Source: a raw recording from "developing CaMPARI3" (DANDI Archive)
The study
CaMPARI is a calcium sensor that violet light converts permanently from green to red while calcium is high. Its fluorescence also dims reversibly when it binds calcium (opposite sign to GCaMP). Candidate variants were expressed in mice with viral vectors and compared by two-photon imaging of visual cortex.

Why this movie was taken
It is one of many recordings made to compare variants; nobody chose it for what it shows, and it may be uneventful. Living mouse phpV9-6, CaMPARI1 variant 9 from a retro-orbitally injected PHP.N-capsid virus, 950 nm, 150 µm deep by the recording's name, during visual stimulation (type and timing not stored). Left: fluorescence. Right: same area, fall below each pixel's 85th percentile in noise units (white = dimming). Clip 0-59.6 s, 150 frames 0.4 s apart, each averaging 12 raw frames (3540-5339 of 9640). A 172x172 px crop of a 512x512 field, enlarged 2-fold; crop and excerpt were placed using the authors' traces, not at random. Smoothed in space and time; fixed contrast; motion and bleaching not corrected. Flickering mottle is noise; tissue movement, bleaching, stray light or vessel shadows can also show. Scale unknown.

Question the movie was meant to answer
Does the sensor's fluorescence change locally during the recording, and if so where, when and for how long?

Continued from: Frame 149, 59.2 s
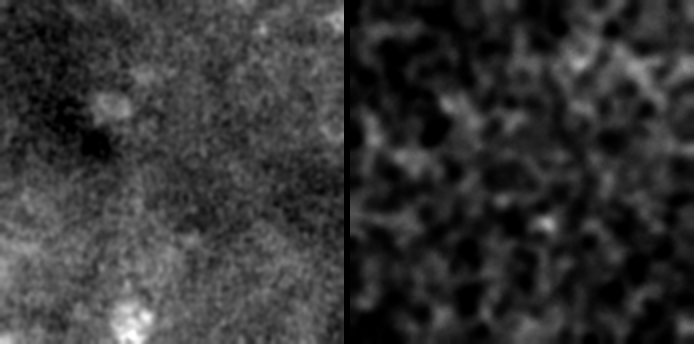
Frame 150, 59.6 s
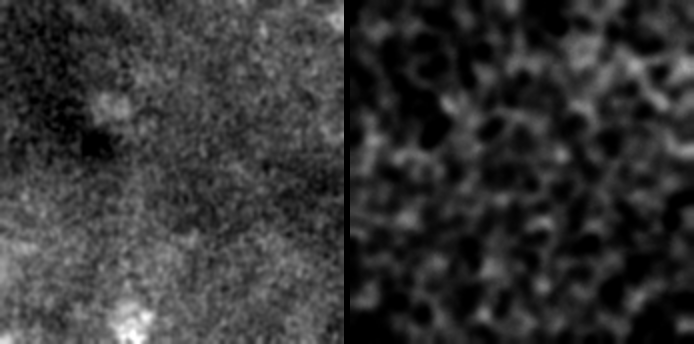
The neuropil ends the clip at almost its deepest dimming, strongest on the far side, so this last episode's recovery is not seen. The far-side band partly separates into a spot and a tail, while a small round spot and a curved streak strengthen nearby. Calcium entry into many processes remains possible, but no labelled structure matches these shapes, which suit noise on a broad loss better.

The compact focus between the somata weakens and bends into an arc within 0.4 s; a fixed active process should fade without reshaping. The upper soma stays dim on both its sides, a few percent more than the neuropil beside it. A modest calcium rise or a change of focus could do that. The lower soma remains bright but has lost about as much as its surroundings.

Overall, the sensor's fluorescence falls broadly near 14-24 s and recovers, then declines in steps from about 39 s to the end, with only a partial recovery near 49 s. The tissue does not move sideways enough to explain this. Blood volume, depth shifts and neuropil activity cannot be separated, and neither soma shows a convincing calcium response.

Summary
Cortical neurons express CaMPARI1 variant 9, which dims reversibly when calcium entering during spikes binds it and brightens again as calcium is cleared. Two bright bodies, probably somata, sit in labelled neuropil, one beside a probable vessel shadow. Until about 13 s the neuropil stays near baseline. It then dims by up to about 4% of its brightest level, starting on the vessel side, deepest at 17.6-18.0 s, and recovers fully by about 24 s, last on the far side. It is brightest near 32-34 s. From about 39 s it declines in steps, mainly on the far side: a dip near 46 s, an only partial recovery near 49 s, then a deepening loss that passes the first episode and reaches nearly 5% at 58-59.6 s. The upper soma dims as a whole by about 7% near 16.8 s and by smaller amounts at other times; the lower soma follows its surroundings. Sideways movement is negligible. A neuron sharpening into focus near 15 s suggests one depth shift.

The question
The movie answers partly. Fluorescence does change: broad patches of neuropil dim for seconds near 14-24 s (18.0 s) and from about 39 s to the end (46.0, 56.0 and 59.6 s), against a quieter start (0.0 s). The first episode reverses, so bleaching alone cannot explain it. A local calcium response is not established. The best candidate is the upper soma at 15-17.6 s, which loses about twice as much as its neuropil over its whole body. Against it, a few neuropil patches dip as far, most of the loss is regained in about a second, and the original CaMPARI unbinds calcium slowly (PMC6202339). A neuron in another recording of this mouse fell by about 13% and took over two seconds to regain half. The thin process beside the upper soma, down about 6% at 46-48.4 s, is a second, weaker candidate. In mouse visual cortex, gratings also dim plain GFP as vessels widen (PMC12119086), so calcium, blood volume and depth shifts cannot be separated here. Without stimulus times no response can be called visual.

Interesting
1. The first dimming crosses the tissue: the vessel-side third is half down by 14.4 s and the middle by 15.6 s, and half-recovery comes near 20 s for both but only near 23 s on the far side. A vascular response passing between neighbouring vessels, a tilting brain or activity moving through the neuropil could do this. Confidence in the pattern is moderate, in calcium low. A calcium-insensitive label imaged alongside, with pupil and running records, would separate these; blocking spikes with tetrodotoxin should remove activity-driven dimming and the blood flow it drives, so vessels need watching too.

2. The vessel shadow grew by about a tenth at 15.2 s, as the first dimming built up, but was back before the dimming peaked and stayed its usual size relative to the tissue at 55.6 s. The vessel in this plane therefore does not track the loss; vessels above it might. Low confidence; a dextran-filled vasculature imaged in several planes would test it.

3. A neuron near the lower soma shows a rim with a darker centre near 15 s, suggesting that the sensor stays out of the nucleus. Moderate confidence for that cell; the upper soma shows no such rim on average. A nuclear marker and a z-stack would test it, and would help define somatic regions for measuring calcium.

